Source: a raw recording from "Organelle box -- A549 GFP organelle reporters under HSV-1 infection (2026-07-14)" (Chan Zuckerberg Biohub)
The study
Live A549 human lung adenocarcinoma cells, each well carrying one GFP-tagged organelle marker, are left uninfected or given mCherry-tagged herpes simplex virus 1 (HSV-1) at MOI 3 and imaged by spinning-disk confocal.

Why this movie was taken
It is one of 32 infected fields (wells C4, D4) for this marker, alongside 18 uninfected control fields (A4, B4), in a collection comparing organelle reporters with and without infection. Nobody chose it for what it shows. One field in four panels: top left, GFP-tagged MAP1LC3B (autophagosome marker), maximum projection that may not span the whole cell depth; top right, label-free phase, one plane; bottom left, viral mCherry, which fills infected cells, one plane; bottom right, Hoechst (DNA), one plane. Seven frames, at 0, 3, 6, 9, 12, 15 and 18 h after virus was added; 0.351 µm per pixel. Cells can move, divide or detach unseen between frames. Fluorescence is reduced in size, with gamma 0.7 and fixed contrast; the brightest parts can saturate. Bleaching, drift and focus are uncorrected.

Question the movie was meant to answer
Over 18 h after virus is added, do the LC3B signal, cell shape, viral mCherry and nuclear DNA stain change, and if so when and in which cells?

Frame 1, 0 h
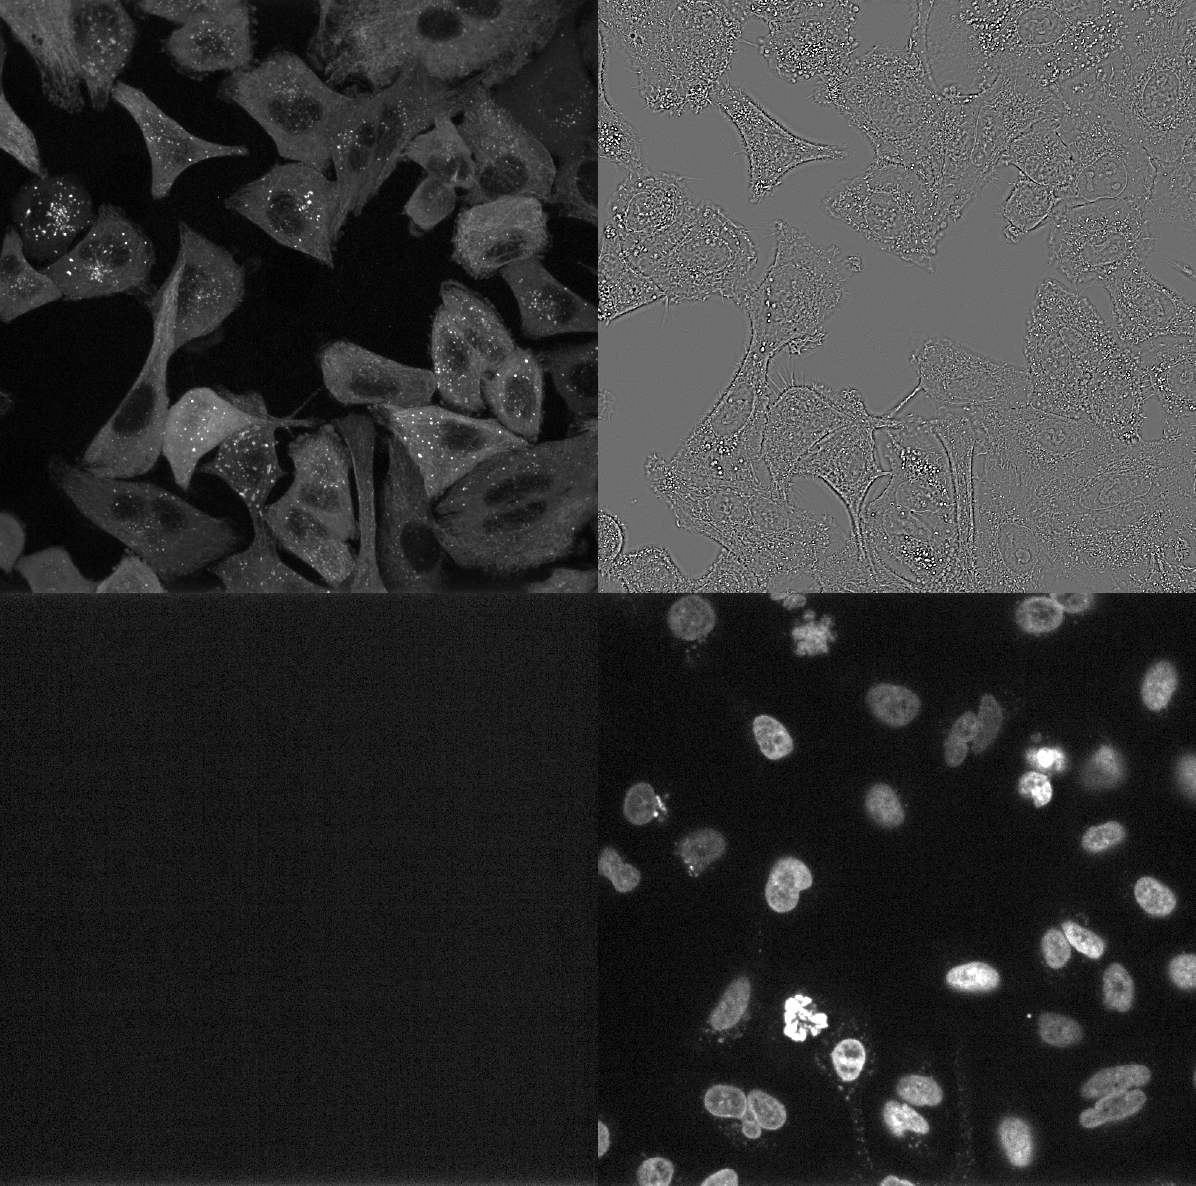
A549 cells are epithelial-derived lung cancer cells that continually recycle their cytoplasm by autophagy. LC3B is normally mostly soluble; when its lipidated form is attached to forming autophagosomes it concentrates into puncta, which disappear as autophagosomes fuse with lysosomes and are degraded. Puncta number therefore reflects the balance of formation and clearance, not autophagic flux itself. HSV-1 delivers its genome to the nucleus, where it is transcribed and replicated. In other work, its ICP34.5 protein binds Beclin 1 and, with Us11, restrains autophagy, so infection could raise or lower LC3B puncta. The mCherry should report viral gene expression, lagging entry.

At 0 h the cells are at a pre-expression baseline: mCherry is indistinguishable from background, which does not exclude virus already bound or entering. Spread, adherent cells hold diffuse LC3B, usually weaker in the nucleus, with few to many puncta; one rounded cell at the left is packed with them, so basal autophagy already varies. Most nuclei are smooth ovals, but some are lobed or paired. One brightly condensed rosette lies in a cell without a dark nuclear area, probably in mitosis; a few compact, bright nuclei may be dividing or dying. These abnormalities precede detectable viral expression, so they cannot simply be credited to it.

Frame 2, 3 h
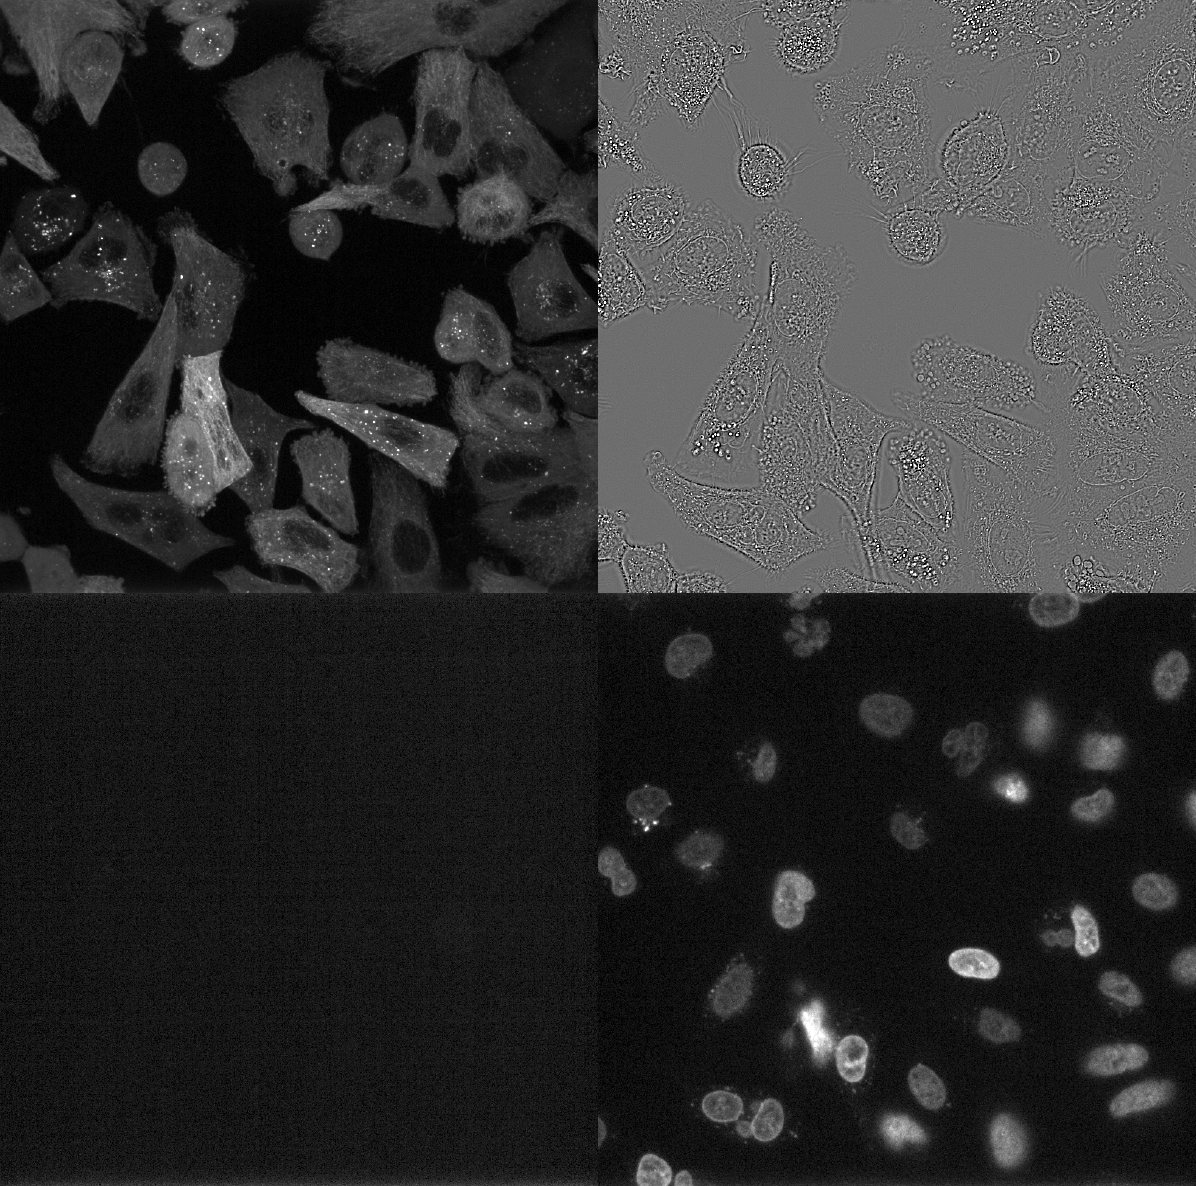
Between 0 and 3 h A549 cells begin to lose their spread shape, and viral reporter expression is just starting in one cell: a faint mCherry haze lies over the lobed cell right of centre, while all others stay at background. LC3B-labelled cells shrink from about 69% to 63% of the field, whereas two uninfected fields become more covered, so ordinary imaging stress is an unlikely explanation; early viral effects on adhesion are probable. The isolated triangular cell in the upper left and a puncta-bearing cell near the centre have probably become the two small spheres with fine, hair-like processes, likely retraction fibres left as adhesions let go. Their nuclei look smaller and dimmer rather than condensed, which argues against mitotic rounding.

The LC3B response is not uniform: the packed rounded cell keeps its puncta, while most neighbours still combine diffuse signal with variable puncta. Where the bright rosette lay there is now an elongated, still-condensed DNA mass in an LC3B-bright cell, pressed against a smoother cell that shows only a small, faint DNA body. Grossly unequal or failed division, or death, is plausible. Many other nuclei are dimmer; uninfected nuclei do not dim over this interval, so bleaching alone is unlikely, though focus or loosening chromatin could contribute.

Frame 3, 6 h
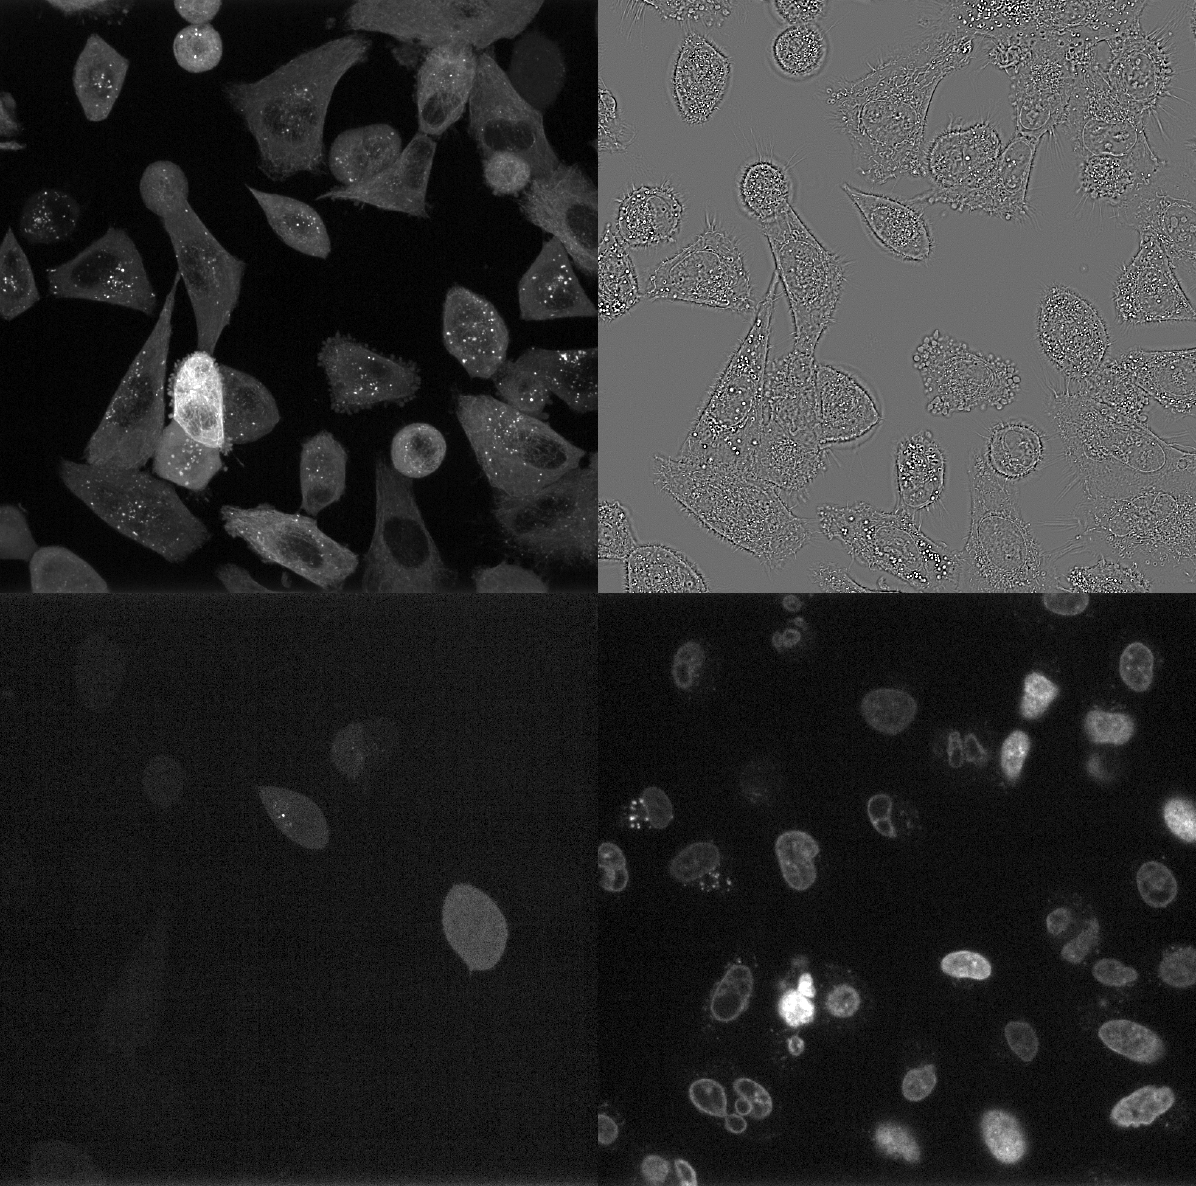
Between 3 and 6 h a minority of cells begin making clearly detectable viral protein: mCherry fills the oval cell right of centre and the small central cell, and is faint in several others, including the sphere at upper left and the triangular lower-left cell. This staggered onset probably reflects differences in viral dose and cell state.

Host chromatin is reorganizing too. Several nuclei now have Hoechst-stained rims around dim, compartmented interiors, as expected if viral replication compartments push chromatin outward, as in other HSV-1-infected cells (PMC6832731). They include the central mCherry-positive cell and a multilobed lower-left cell whose mCherry is only barely above its surroundings, so a strong nuclear change can accompany very weak reporter.

The population is pulling in: LC3B-labelled cells now cover about 49% of the field, down from 63%, while uninfected fields keep filling. Rounding does not track mCherry cell by cell: a bright triangular cell has apparently become a sphere without clear signal, while the central sphere has probably re-spread into a spindle, so its earlier loss of adhesion was reversible. LC3B puncta are prominent in both mCherry-positive and mCherry-negative cells. The abnormal condensed DNA is now a compact, lobed mass in a contracted, LC3B-bright cell; the smooth neighbour holds only a tiny nucleus. Failed mitosis or death remains plausible.

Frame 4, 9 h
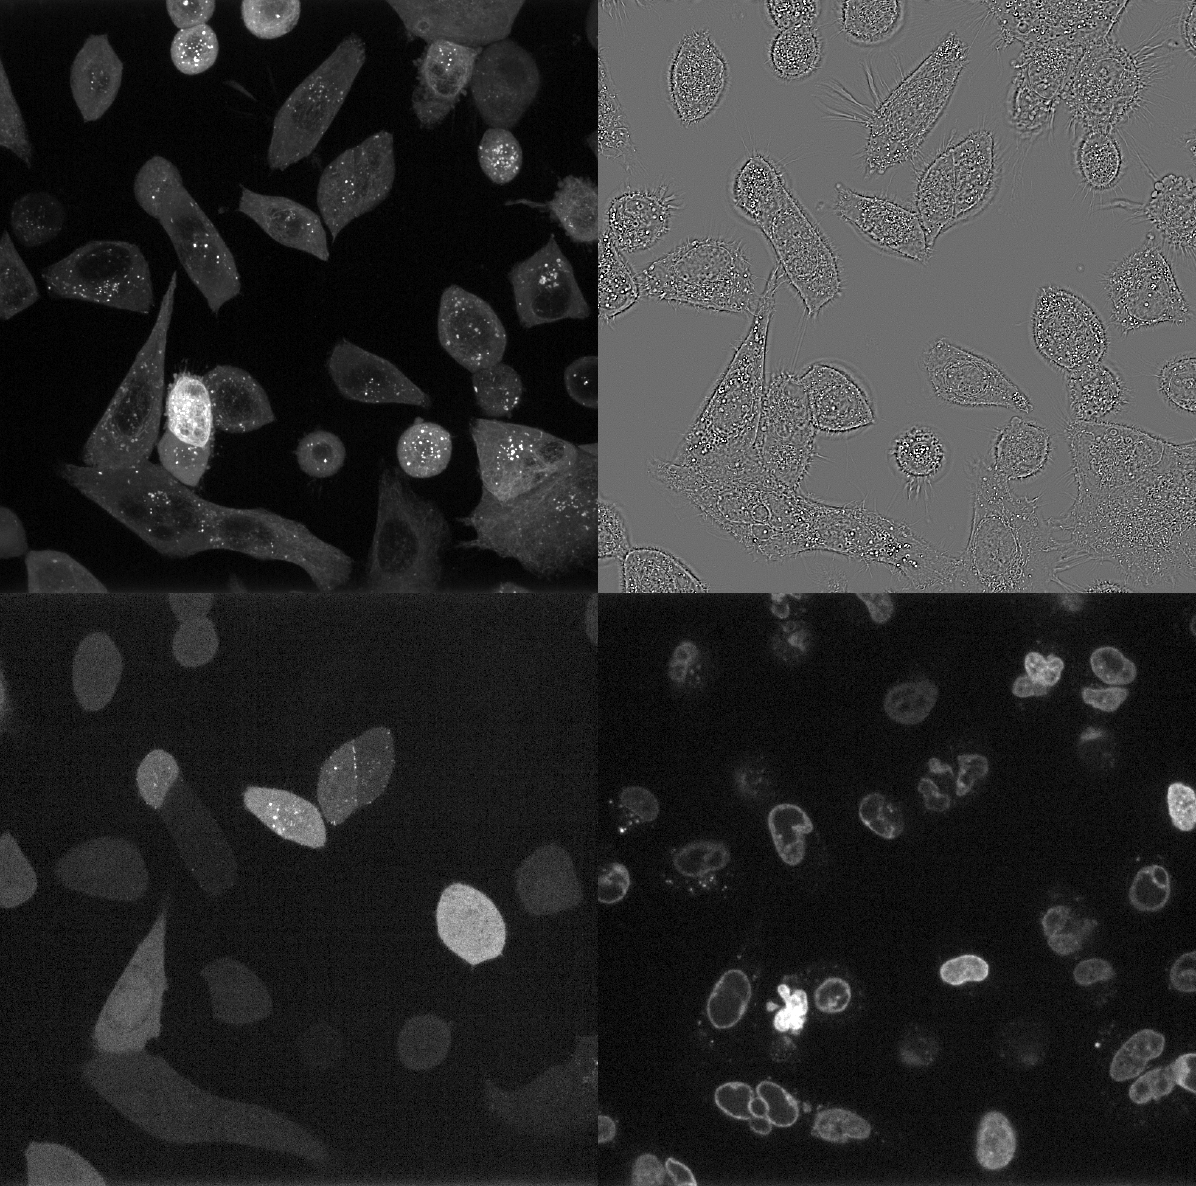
Viral gene expression is now spreading through much of the population, probably because more cells have passed the early phase of infection. mCherry brightens in the oval and small central cells and appears in many others. The multilobed lower-left cell rises from barely detectable to weakly positive. That cell also appears continuous with its right-hand neighbour: mCherry runs evenly through both with no step between them, and the neighbour, about twice as rich in LC3B at 6 h, has lost part of that excess. Its nucleus still lacks a chromatin rim, so viral protein has probably flowed in from the infected cell. This suggests virus-driven cell fusion with mixing under way, though overlap is not excluded. The upper central pair instead keeps a boundary, marked by mCherry dots that might be viral material at the contact.

Adhesion continues to fail, with labelled cells now covering about 41% of the field: the large upper cell retracts to a spindle, leaving fibres, without clear mCherry. Chromatin rims become clearer in several nuclei. LC3B puncta remain mixed: the lower-right sphere gains many large puncta with faint mCherry, but other positive cells gain none obviously. The cell with condensed, increasingly lobed DNA still lacks clear mCherry.

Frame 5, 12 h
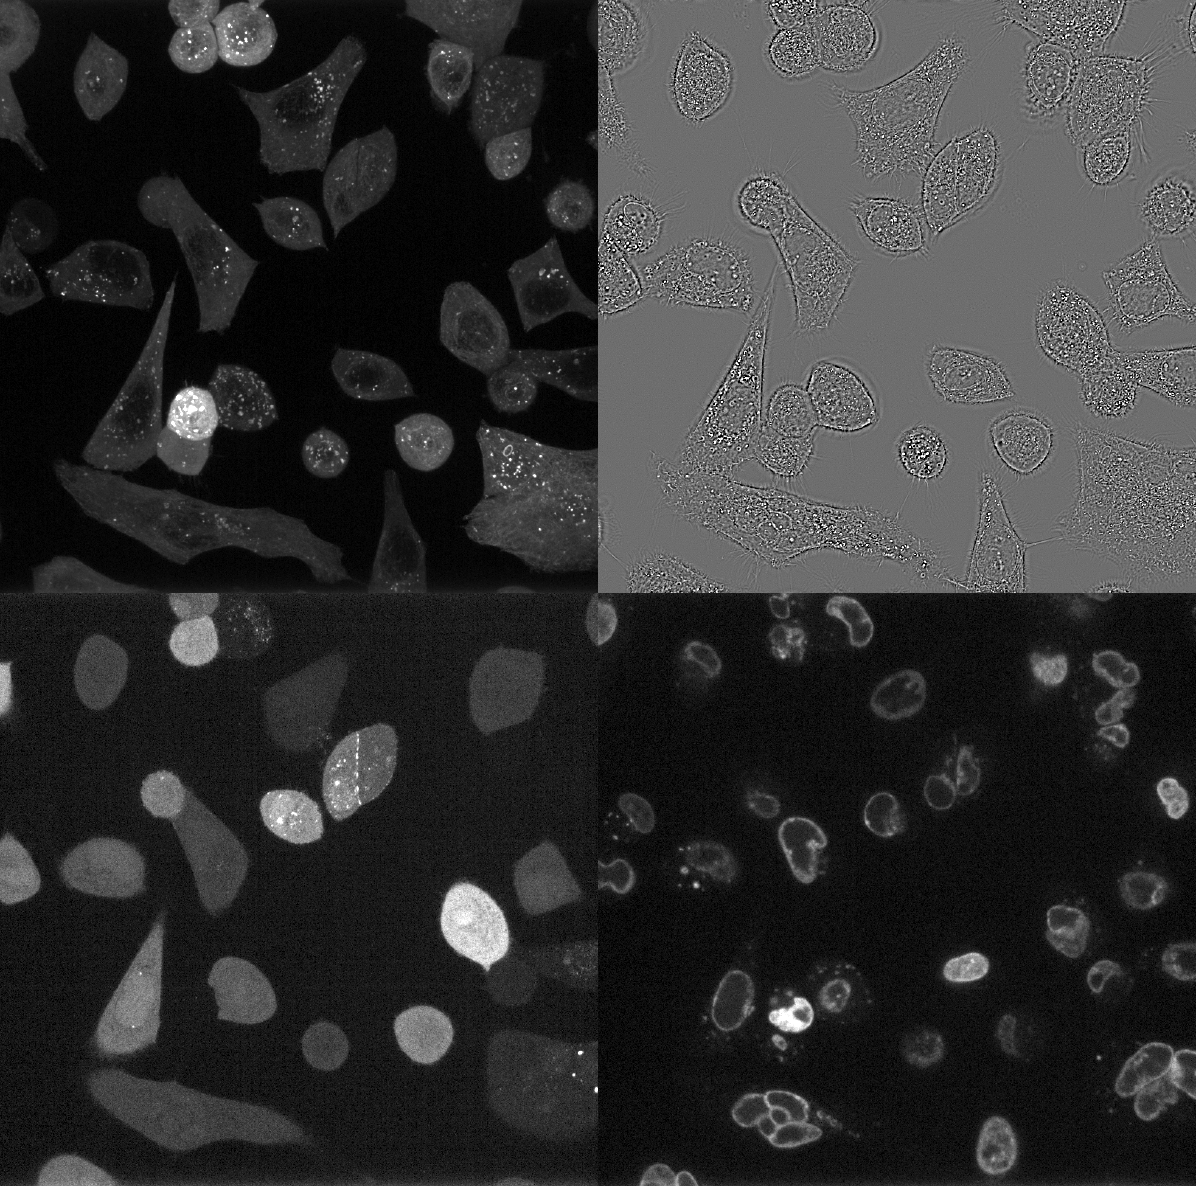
Infection now progresses in most visible cells: mCherry rises in the lower-right sphere, the oval cell and the triangular cell, and first appears clearly in the large upper cell. That cell has re-spread, so its retraction was reversible. Chromatin rims sharpen in many positive nuclei, whereas two mCherry-negative cells keep evenly stained nuclei, strengthening the link between infection and chromatin displacement.

Fusion in the lower-left cell is now better supported: the right-hand nucleus has joined the cluster within one continuous cytoplasm of even LC3B, and gained a rim. Nuclei probably gather along microtubules after viral fusion proteins merge the membranes. A second fusion appears at the lower right. At 9 h an LC3B-rich, mCherry-negative cell met a larger, mCherry-positive, LC3B-poorer one at a sharp border; now mCherry runs through both, their diffuse LC3B matches, and their nuclei touch. The upper central pair remains separate, with more mCherry dots at its contact, possibly particles sorted there for cell-to-cell spread.

LC3B puncta diverge between positive cells. The lower-right sphere loses most large puncta as mCherry rises, through clearance or reduced formation, while the large upper cell gains puncta. The condensed-DNA cell is rounder, still without clear mCherry.

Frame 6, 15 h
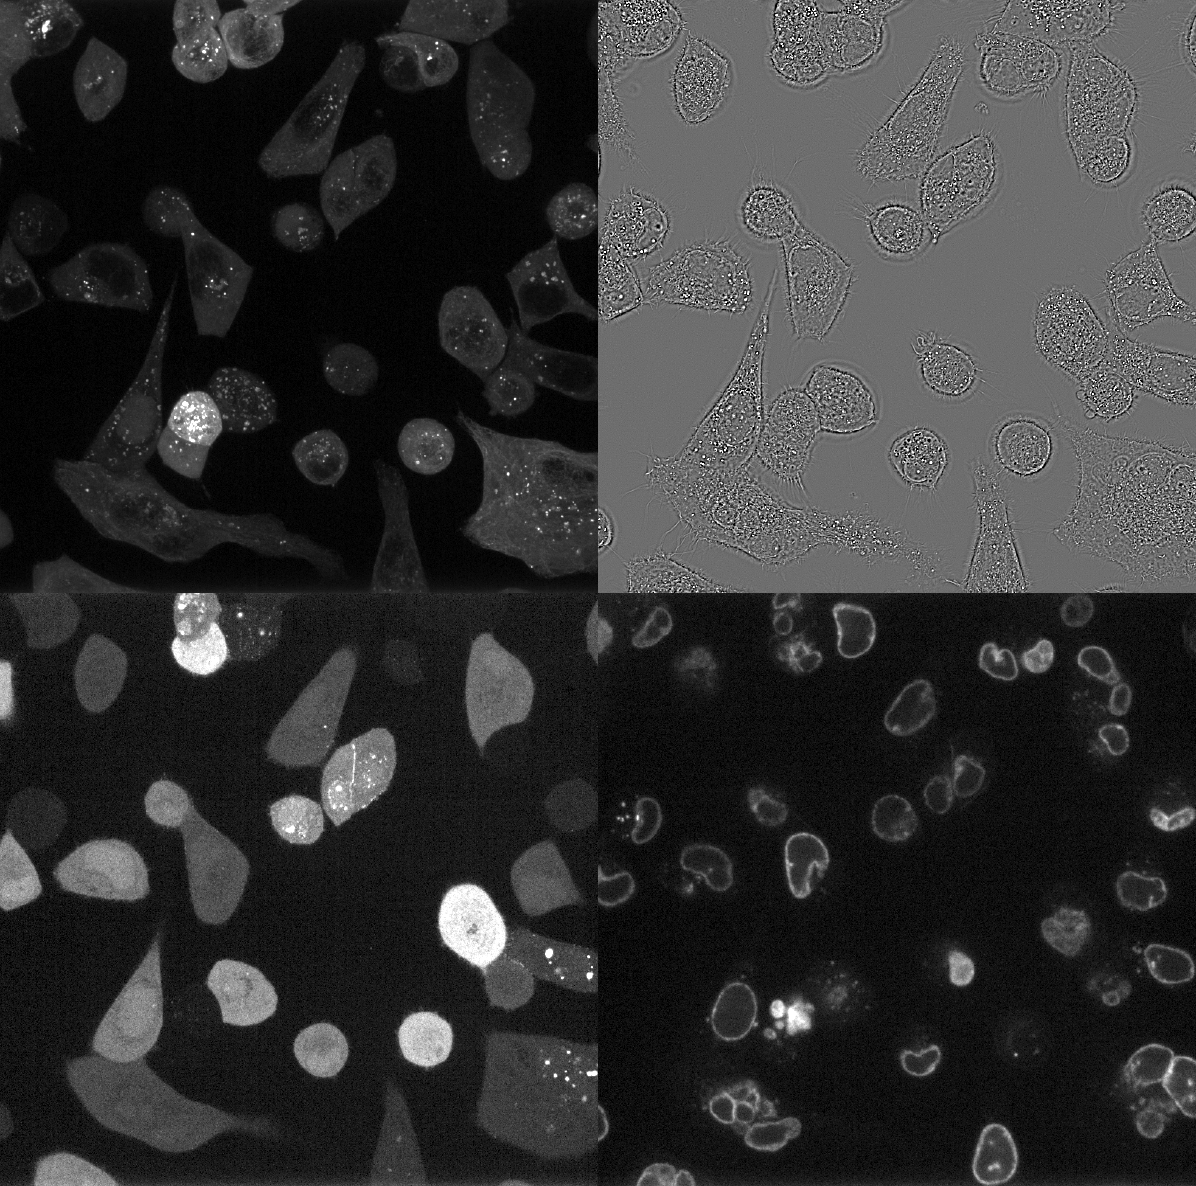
Infection is now reaching late-expressing cells, and one of them supports the chromatin link directly. The tapered cell at the bottom was mCherry-negative with an evenly stained nucleus at 12 h; it is now positive and its chromatin forms a rim. Two rounded cells at the left and right edges also turn faintly positive. Slow primary infection or second-round spread could explain this late onset. mCherry keeps rising in the oval and lower-right spherical cells, and large foci build up in several cells, perhaps viral assemblies or protein held in endosomes or lysosomes.

LC3B changes compartment in the still-spread triangular cell: its nucleus, about half as bright as the cytoplasm at 12 h, is now about 1.7 times brighter, because nuclear signal rises while cytoplasmic signal falls. A leakier nuclear envelope or retention of soluble LC3B is possible.

The small central cell rounds, the large upper cell narrows again, and the syncytium pulls in around crumpled nuclei. However, the isolated spindle cell near the centre also rounds without mCherry, so rounding still is not specific to reporter expression.

The condensed DNA has broken into separate round bodies, making death more likely than delayed mitosis. That LC3B-bright cell now carries very faint mCherry with a few dots, long after its DNA condensed. Elsewhere LC3B puncta show no shared trend.

